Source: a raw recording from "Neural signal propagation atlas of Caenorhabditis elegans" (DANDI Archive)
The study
The authors activate single head neurons of immobilized, awake C. elegans one at a time while imaging calcium across the head, to ask how activity passes between neurons and how this compares with the anatomical wiring.

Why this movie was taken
It is one of many such recordings, an excerpt not chosen for its content, so it may be uneventful. Young adult, wild-type background (AML462), with nuclear GCaMP6s (brighter = more calcium) and the light-activated actuator GUR-3/PRDX-2 throughout the neurons. Left: fluorescence; small spots are neuronal nuclei, much larger blobs are probably not neurons. Right: dF/F against the first 8 s, orange up, blue down, saturating at +/-60%, each frame averaged with the one before. Two-photon pulses: AVEL, 7.7-8.2 s (ring 39% from left, 58% from top of each panel); an unidentified neuron, 38.5-39.0 s (39%, 70%). The ring appears 3 s before a pulse and is red during it. Spinning-disk maximum projections of about 25 planes, 2 volumes/s, 0-59.01 s; depth is lost. No motion or bleaching correction: movement gives paired orange and blue edges, and a flash only during a pulse can be artefact. Scale not recorded; view may be rotated or mirrored.

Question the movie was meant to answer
Does calcium change in the targeted neuron or in other neurons after each pulse, and if so where, when and in which direction?

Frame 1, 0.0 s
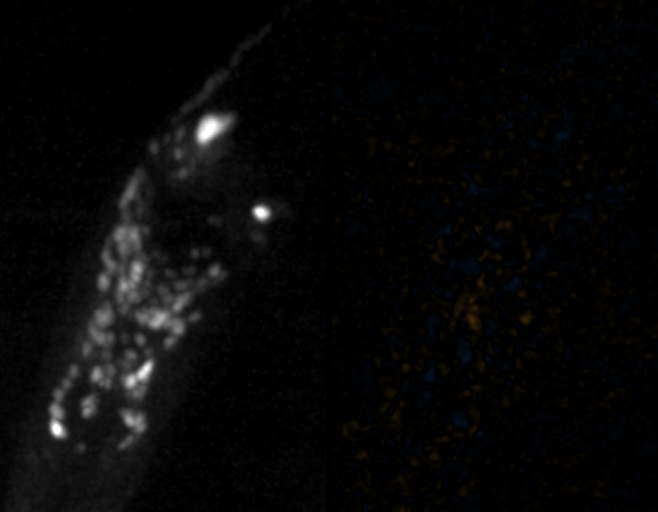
The head nervous system of this immobilized, awake worm is at rest in the experimental sense: no neuron has been stimulated, though spontaneous activity can continue. The neurons' nuclei crowd into ganglia that, in C. elegans, surround the pharynx and the nerve ring, where their processes connect. The dense cluster is probably these ganglia, with the nose toward the tapering end and sparser nuclei ahead. The two very bright anterior bodies may not be neurons.

Neurons here are known to signal largely through graded voltage changes, using chemical synapses, gap junctions and diffusing neuropeptides. Depolarization admits calcium, which nuclear GCaMP6s reports with a delay and smoothing. Resting brightness mixes calcium with expression level, so a bright nucleus is not necessarily an active one.

The first pulse will drive AVEL, a premotor interneuron known to promote backward movement, through the light-sensing GUR-3/PRDX-2 system. Its partners could then rise, fall or stay unchanged.

For now, calcium across the ganglia lies close to its baseline, with only faint, scattered differences. A weak positive patch lies near the AVEL site, before any light; it is probably spontaneous fluctuation, slight movement or noise, and cautions against crediting every later rise there to the pulse.

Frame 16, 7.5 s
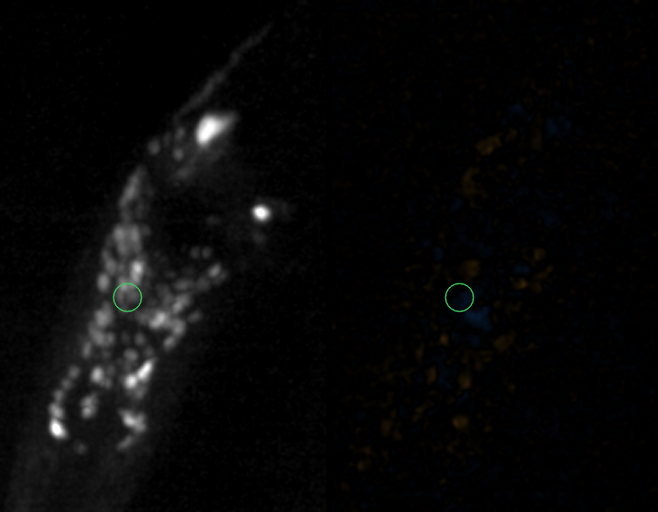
The head neurons remain unstimulated: the first pulse is still a fraction of a second away, so nothing so far can be a response to AVEL. Across the ganglia, calcium stays near baseline, and the nuclei keep their positions and relative brightness.

The most noticeable change is a weak dip just beside and behind the AVEL site, where the signal sat slightly above baseline at the start, faded within a second or so, rose faintly again around 4 s, and is now below. A neuron there may be fluctuating spontaneously, as neurons in awake worms are known to do, but overlapping nuclei shifting slightly in depth could produce the same sequence. The mixed weak rises and dips elsewhere, growing over the last two seconds and reaching the sparse anterior nuclei, look more like a small head movement than coordinated activity.

AVEL's partners therefore enter the pulse with no strong shared activity, but a small decrease near the target already exists and should not be read as evoked inhibition.

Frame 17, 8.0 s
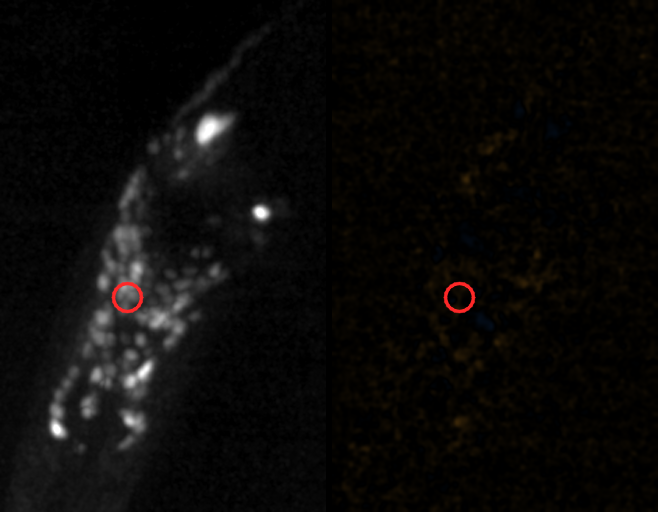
AVEL is now being stimulated, but no calcium response can yet be assigned to it. Two-photon light should be engaging GUR-3/PRDX-2, a receptor-like protein and a peroxiredoxin that together sense light and hydrogen peroxide. Depolarization must then build up and calcium must reach the nucleus before GCaMP6s brightens, so a quiet first fraction of a second does not mean the neuron failed to respond.

The nucleus at the AVEL site looks slightly brighter in raw fluorescence, yet its dF/F stays close to zero. A faint positive haze appears across the whole field at the same moment, even outside the worm where there are no neurons, so it is probably pulse light reaching the camera. The same light could explain why dim nuclei across the ganglia look a little clearer.

The earlier dip beside AVEL is smaller but persists, and the added light could mask part of it. Whether AVEL or its partners respond has to be judged once the pulse ends.

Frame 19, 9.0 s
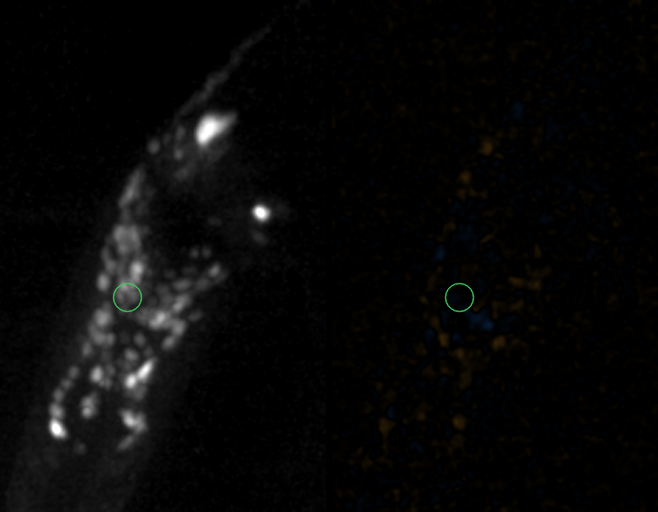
AVEL shows no detectable calcium rise in the first 0.8 s after its pulse: its site returns to baseline, or just below it, and the slight raw brightening noted during the pulse has not grown into a sustained signal. The field-wide haze has gone, which supports stray pulse light rather than neural activity; its trace at 8.5 s is expected because successive frames are averaged.

With that light gone, the dip beside and behind AVEL is clear again and slightly broader. Because it predates the pulse, it is more likely a continuing fluctuation or depth shift than inhibition by AVEL. A few nuclei farther back are weakly above baseline, but these rises are scattered, mixed with small dips, and some were present before or during the pulse.

AVEL may have been driven too weakly, or its calcium may still be building: GUR-3/PRDX-2 signalling and calcium entry into the nucleus can take seconds, so a later response remains possible.

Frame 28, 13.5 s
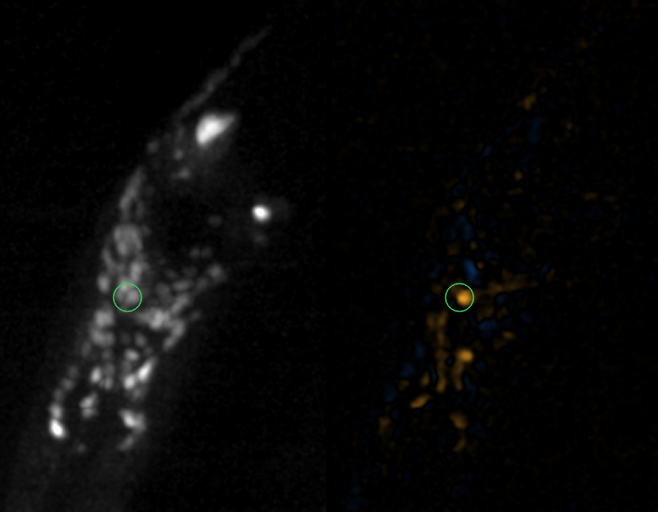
AVEL's calcium now rises, several seconds after its pulse. Its nucleus is barely above baseline from 10 s, while the head is shifting slightly, then climbs from 11.5 s and is about 70% brighter by 13.5 s, as a compact, nucleus-sized signal. No pulse light is present, so stray light cannot explain it. The delay of about 4 s suits slow GUR-3/PRDX-2 signalling: in three other worms of this dataset, identified targets also began to rise 3.5-5 s after their pulse. AVE is known to fluctuate spontaneously together with AVA, its partner in the backward-command circuit [PMC12124738], so a spontaneous rise stays possible.

Just ahead of AVEL, the brightest nucleus of the group starts to dim at about the same time, losing roughly a fifth of its signal by 13.5 s. It fades without moving aside, so falling calcium is plausible.

A second nucleus, at the next target's site, also strengthens from 13.0 s. It was weakly raised around 10 s and had faded by 12 s, so it may fluctuate by itself or shift with the streak-like rises around it. The dip beside AVEL persists but is weaker, giving no support for inhibition there.

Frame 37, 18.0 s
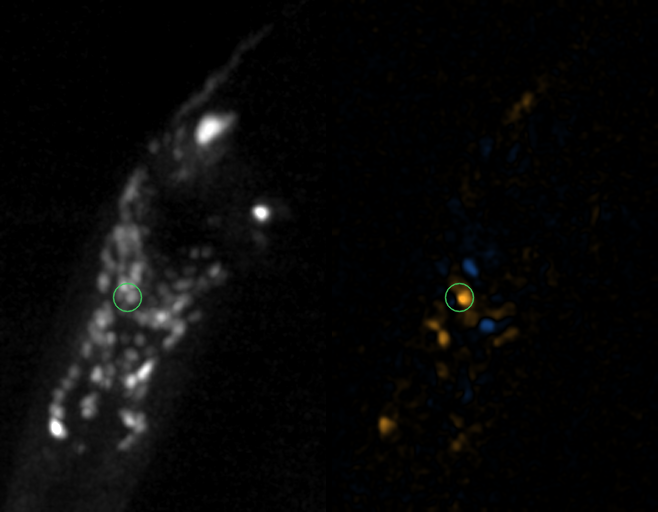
AVEL's calcium stays high for at least 5 s: its nucleus is about twice its baseline brightness at 15 s, drops by up to 40 percentage points within half a second at 15.5 s, then holds near +75-90% to 18 s. Lasting depolarization or slow calcium clearance from the nucleus could sustain it. The abrupt partial drop is too fast for clearance and coincides with a change across many nuclei, so displacement contributes to the size of the signal but not to its persistence.

The streak-like rises behind AVEL and the nucleus at the next target's site fade together between 15 and 16 s. This points to a small head or depth shift and weakens the case that those earlier rises were neural.

The nucleus just ahead of AVEL behaves differently: it keeps dimming smoothly, by about a third now, with no clear step at the shift, so its calcium is probably falling. A nucleus farther beside and behind AVEL also dims, mostly gradually, but it began before the pulse. Two nuclei behind AVEL and a bright far-posterior one rise; the stronger of the two was already raised by 9-10 s and jumps at the shift, so activity and movement are mixed there. A partner of AVEL could fall as it rises, but inhibition by AVEL is not established.

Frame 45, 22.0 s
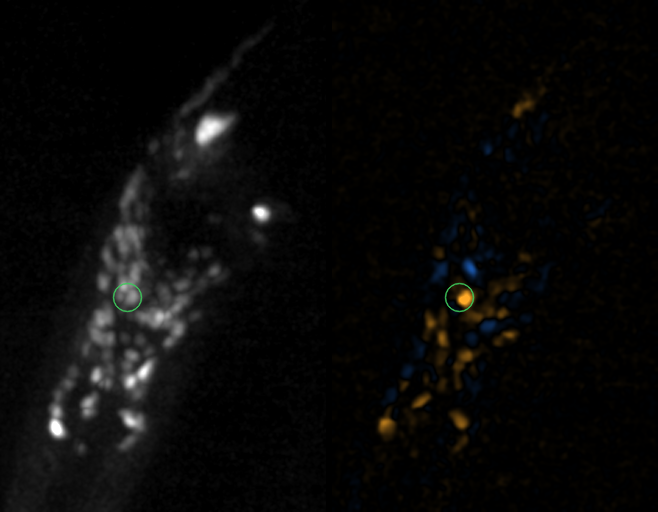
AVEL's calcium remains high through 22 s, about 9 s after it began its steep climb, with no sign of decay. The compact signal survives several changes in the surrounding pattern, which strengthens the case for sustained calcium in this nucleus. Prolonged GUR-3/PRDX-2 signalling or a spontaneous backward-command state could maintain it, and nothing here separates the two.

Just ahead of AVEL, the dimming nucleus continues to fade smoothly, to about 40% below baseline, and a second nucleus beside it has been falling gradually since about 13-16 s. Backward- and forward-command interneurons are thought to inhibit each other [PMC12124738], and AVA and the RME motor neurons are anti-correlated in other recordings [PMC13661047], so these could be cells that are quiet during a backward state. Their identity is unknown, and their slow, step-free decline fits falling calcium better than displacement.

The two nuclei behind AVEL and the far-posterior one weaken together at 19.5 s and recover by 20.5 s, which favours a shared shift over partner responses. From 21.5 s, rises and dips appear side by side throughout the ganglia, so the head has probably moved again; this broad pattern is not evidence of activity spreading from AVEL.

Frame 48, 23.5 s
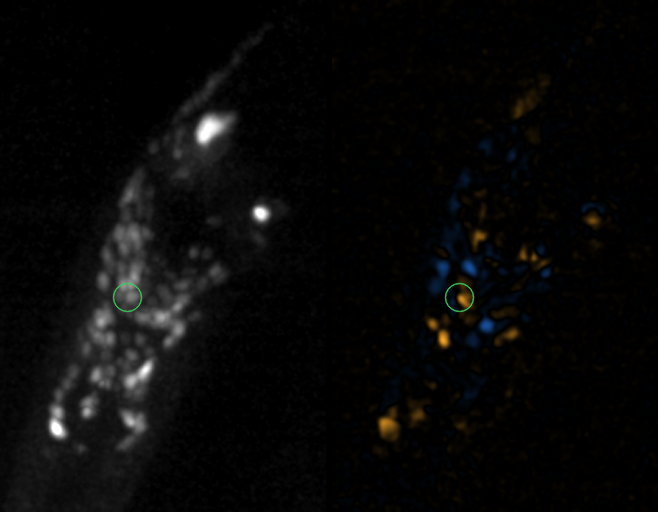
AVEL's calcium signal weakens for the first time since the abrupt drop at 15.5 s: still strong at 22.5 s, it dims through 23.0 and 23.5 s to about +50%, leaving a narrower patch beside a faint decrease. This could be the start of recovery, as calcium entry stops and calcium is cleared from the nucleus. However, the head moves at the same time: the small bright anterior body is displaced and gains paired rise and dip edges, and many scattered rises in the posterior ganglia fade together, so displacement could account for some of the loss.

The remaining pattern resembles the one after the shift near 16 s, with two raised nuclei behind AVEL, a raised far-posterior one and a compact dip beside and behind AVEL. AVEL was strong in that earlier state, which hints that part of its decline is real. The two nuclei just ahead of AVEL are now about 35-40% below baseline and do not recover as AVEL dims, so they do not track it closely, at least so far.

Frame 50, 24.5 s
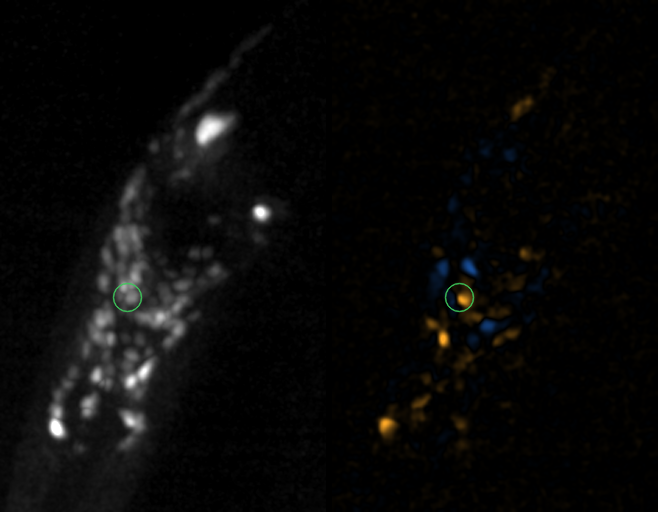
AVEL's calcium is still elevated, about 11 s after it began to rise. Its signal stays dim at 24.0 s, then is brighter and fuller at 24.5 s, just as the paired edges on the small bright anterior body fade and weak rises return among the posterior nuclei. AVEL's signal thus falls and partly recovers together with signs of head movement, so the earlier suggestion that part of its decline was real recovery now looks weaker: most of the loss was probably displacement. A brief calcium fluctuation remains possible, but nothing here shows that AVEL has begun a lasting return to baseline.

The two decreases ahead of AVEL and the dip beside and behind it pass through this shift with little change, as do the raised nucleus behind AVEL and the far-posterior one. The decreases built up gradually, in nuclei that stay in place, so sustained low activity explains them better than an offset from the baseline position. None of them changes in a way that points to new signalling from AVEL.

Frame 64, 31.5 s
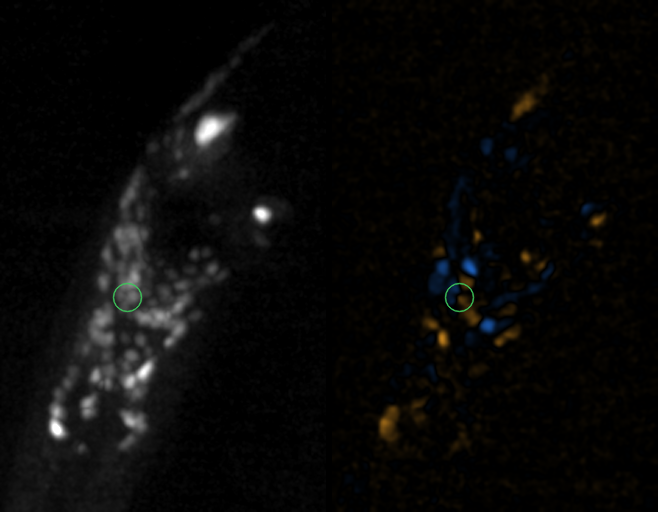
AVEL's calcium now falls most of the way back to baseline, about 14-17 s after it began its steep rise. The signal is still strong at 25.0 s, declines from 25.5-26 s, is roughly halved by 27-28 s, and is faint from 29.0 s, at about +15-20%. Unlike the brief dimming near 23 s, it does not recover. The raised nucleus behind AVEL stays bright through 30.5 s while AVEL fades, so displacement alone is a poor explanation, although scattered posterior rises also fade around 29 s. AVEL has probably repolarized, reducing calcium entry while pumps clear what remains; this fits the end of either an evoked response or a spontaneous backward-command state.

The nuclei around AVEL keep changing. The two decreases ahead of it and the dip beside and behind it hold or deepen after AVEL falls, so they do not follow it on this timescale. An immediate neighbour at the edge of the target site dims to about 25-30% below baseline, while a nucleus just ahead brightens to about 25% above. These gradual changes, without matching movement, suggest slow independent activity rather than inhibition held by AVEL.

At 31.5 s, paired edges on the small bright anterior body indicate another slight head movement.

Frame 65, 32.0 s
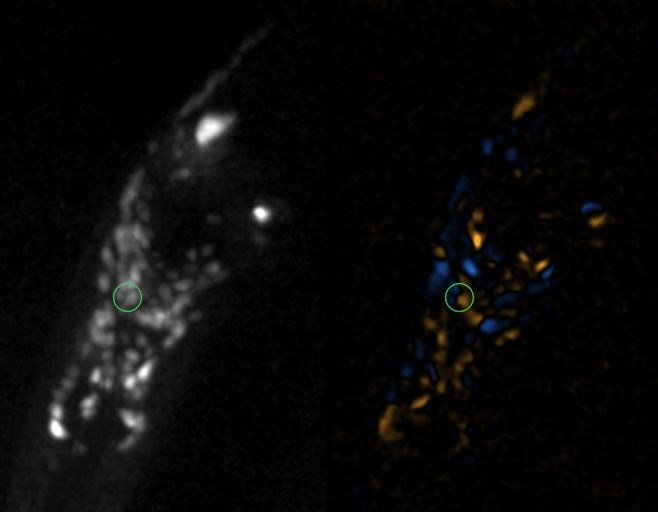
The head is moving again, and this probably explains most of the apparent calcium change across its neurons. Within half a second, side-by-side rises and dips appear from the nuclei ahead of AVEL to the far-posterior ganglion, while the small anterior body's paired edges strengthen. Neurons sharing synapses or gap junctions can change together, but such closely interleaved opposite signs fit nuclei sliding past their baseline positions better. A small muscle contraction or tissue relaxation could cause this in an immobilized, awake worm.

AVEL shows no clear second activation. Its patch is slightly stronger but still weak, with a decrease along one side, so its calcium probably remains near baseline. A narrow rise farther ahead is the sharpest new signal; its onset with the shift makes a calcium event uncertain. The raised nucleus behind AVEL dims as its neighbours change, so its loss is equally ambiguous.

The decreases ahead of AVEL and the dip beside and behind it persist, giving no new sign of inhibition.

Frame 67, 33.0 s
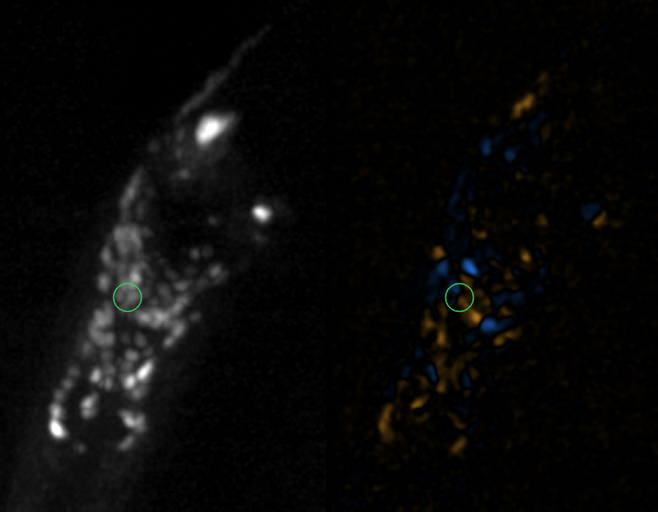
The head is settling back after its brief movement, and the apparent calcium changes that came with it are shrinking. The sharp narrow rise ahead of AVEL is still present at 32.5 s but nearly gone by 33.0 s, while the paired edges on the small anterior body and the alternating rises and dips among neighbouring nuclei weaken. Nuclear GCaMP6s usually takes seconds to decay after a strong calcium rise, and the same spot brightened briefly with the shifts near 12 and 23.5 s, so this was most likely a nucleus sliding past its baseline position each time the head makes the same small movement. That resolves most of the earlier doubt about a calcium event there.

AVEL gives no second activation: its weak patch fades a little further. The raised nucleus just behind AVEL remains, dimmer than before the movement. The decreases ahead of AVEL and the dip beside and behind it pass through this movement without a step, unlike the narrow rise. They therefore look like slow, lasting falls in those nuclei rather than displacement, but they have outlasted AVEL's elevation and still do not show inhibition by AVEL.

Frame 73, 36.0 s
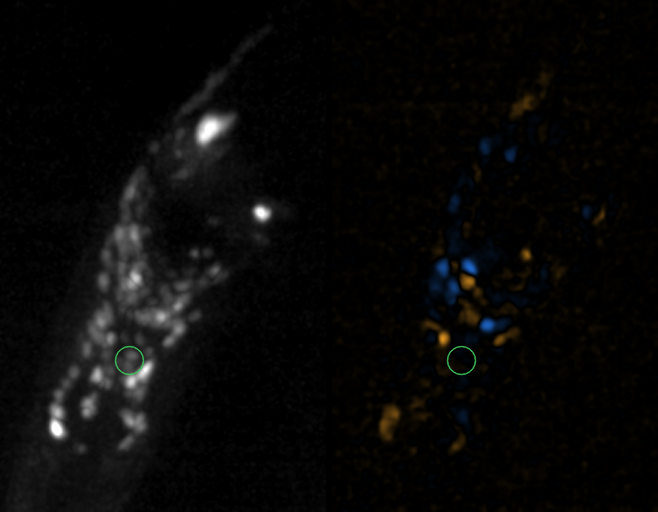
The head nervous system is quiet for most of this interval, then the head shifts just before the second stimulation. AVEL completes its return: its last weak signal fades from 33.0 s and is at baseline by about 36 s, with no new activation. Between 35.5 and 36.0 s many weak rises among the posterior nuclei fade together while the far-posterior rise becomes more compact. So many nuclei changing within half a second, as the edges on the small anterior body also change, points to displacement rather than synaptic signalling.

Two compact rises sharpen at the same moment, one just ahead of AVEL's site and one ahead of the next target. The jump favours movement, but the nucleus ahead of AVEL had already been brightening slowly since about 23 s, so the shift adds to an existing rise, and a gradual calcium increase is likely there. The dip beside AVEL's site is not new either: that neighbour has been dimming since about 25 s, under the marker ring that has now moved away. The older dips persist.

The next target sits near baseline 2.5 s before its pulse. Its neighbours have just changed, so later rises there may not be evoked.

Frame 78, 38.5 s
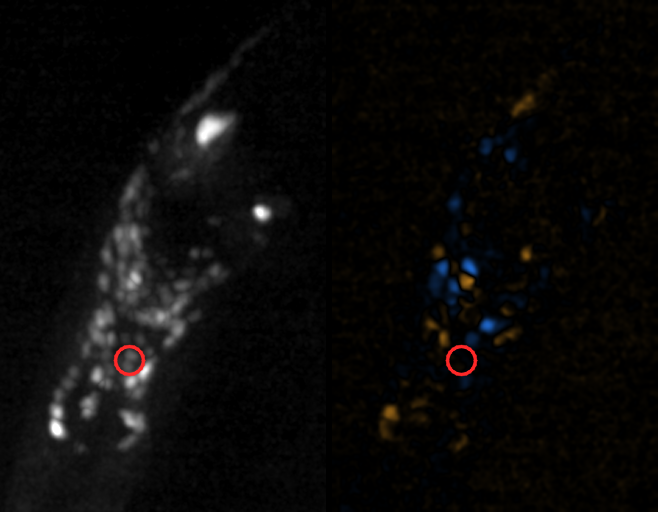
The next target is only now entering its light pulse and shows no calcium change: its dF/F stays near zero through the whole wait and in this first frame. As with AVEL, GUR-3/PRDX-2 would need time to depolarize the cell and raise nuclear calcium, so this silence does not mean failure.

The surrounding ganglia are not perfectly quiet. Between 36.5 and 37.5 s, the rise just ahead of the target weakens, the older raised patch behind AVEL breaks up, and a small rise appears beyond the two decreases ahead of AVEL, all probably from another slight shift. The pattern then holds nearly steady to 38.5 s. A bright nucleus just behind the target has been dimming slightly since about 34 s, and a faint dip beside the target dates from 36.5 s, so neither can be evoked inhibition.

The compact rise just ahead of AVEL's site dims and recovers around 37 s with the shift, but continues the slow brightening of that nucleus since about 23 s, so sustained calcium is the better explanation. AVEL itself is not reactivated; its nucleus is now slightly below its starting level.

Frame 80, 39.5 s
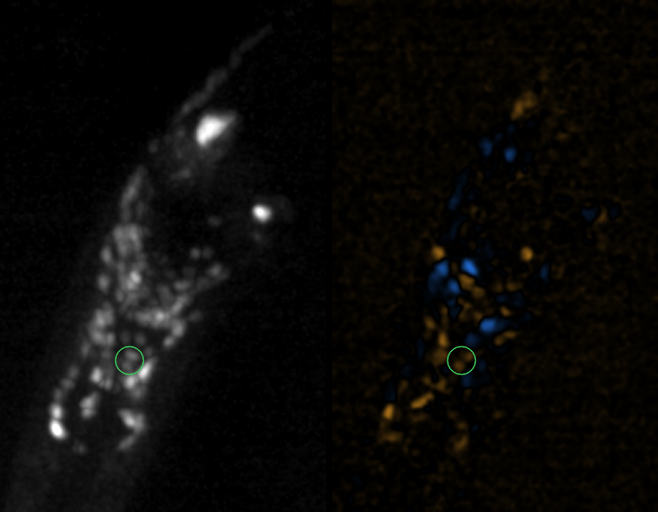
The second target shows a faint rise as its pulse ends, but this cannot yet be called a calcium response. Its site goes from near zero at 38.5 s to weakly positive at 39.0 and 39.5 s, forming two small patches, with another beside it. A positive haze covers the whole field in the same frames, even outside the worm, so stray pulse light probably contributes; frame averaging can carry it into 39.5 s. The patches stand slightly above this haze, so an early GUR-3/PRDX-2-driven calcium rise remains possible if they outlast it.

Several posterior nuclei, including an elongated group behind the target, also rise from 39.0 s. Fast synaptic or gap-junction partners could respond this soon, but the far-posterior signal narrows and small dips appear nearby, which favours a slight shift plus added light. The compact rise ahead of AVEL's site weakens and spreads backward, again without clear AVEL reactivation. The older dips persist.

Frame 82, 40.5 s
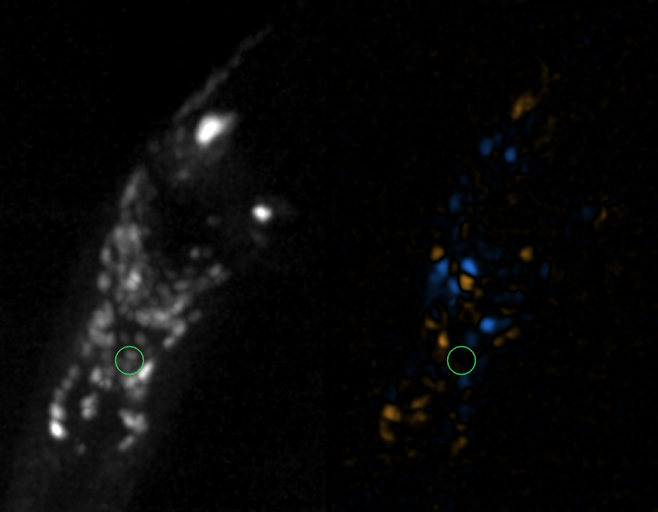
The second target shows no sustained calcium response in the first 1.5 s after its pulse. Its two faint patches shrink to a weak trace at 40.0 s and are gone by 40.5 s. The field-wide haze has already cleared by 40.0 s, so the trace slightly outlasts the stray light. Nuclear GCaMP6s usually decays over seconds, however, so added light and a small shift explain this better than a calcium transient. AVEL's rise came about 4 s after its own pulse, so a slow GUR-3/PRDX-2 response here is still possible.

The nearby rises that appeared with the pulse also fade: the elongated posterior group breaks up by 40.5 s, which weakens the case for fast synaptic or gap-junction partners. Weak dips behind the target become a little more continuous, but some predate the pulse, so inhibition is not shown.

The rise just ahead of AVEL's site becomes compact again, suggesting its earlier backward spread was mostly light or displacement. AVEL itself is not clearly reactivated, and the older dips persist.

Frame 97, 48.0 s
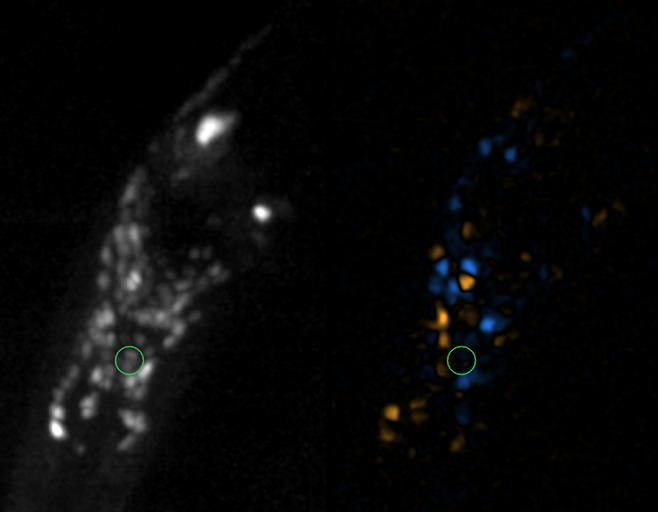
The second target still shows no convincing calcium response 9 s after its pulse ended. Its site flickers from faintly positive near 42 s to faintly negative near 45 s, then sits near baseline at 48.0 s. A slow rise like AVEL's, which began about 4 s after its pulse, would have had time to appear, so the cell was probably not driven strongly enough to load its nucleus with calcium.

A compact nucleus ahead of and to one side of the target does rise, more than any other nucleus in the head after this pulse. It starts near 42.5 s, dips briefly around 45 s and reaches a plateau of roughly +80% by 47-48 s. Small shifts probably cause the flicker, but not the sustained climb. Its delay of 3.5-4 s resembles AVEL's, so it could be a delayed partner, a cell reached directly by stray pulse light, or spontaneously active; a single event cannot tell these apart.

The bright nucleus just behind the target fades to about 35-40% below baseline by 48.0 s. It began before the pulse, so inhibition is unproven. The rise just ahead of AVEL's site and the older dips persist. AVEL is not reactivated; its nucleus has drifted to about 25% below its starting level.

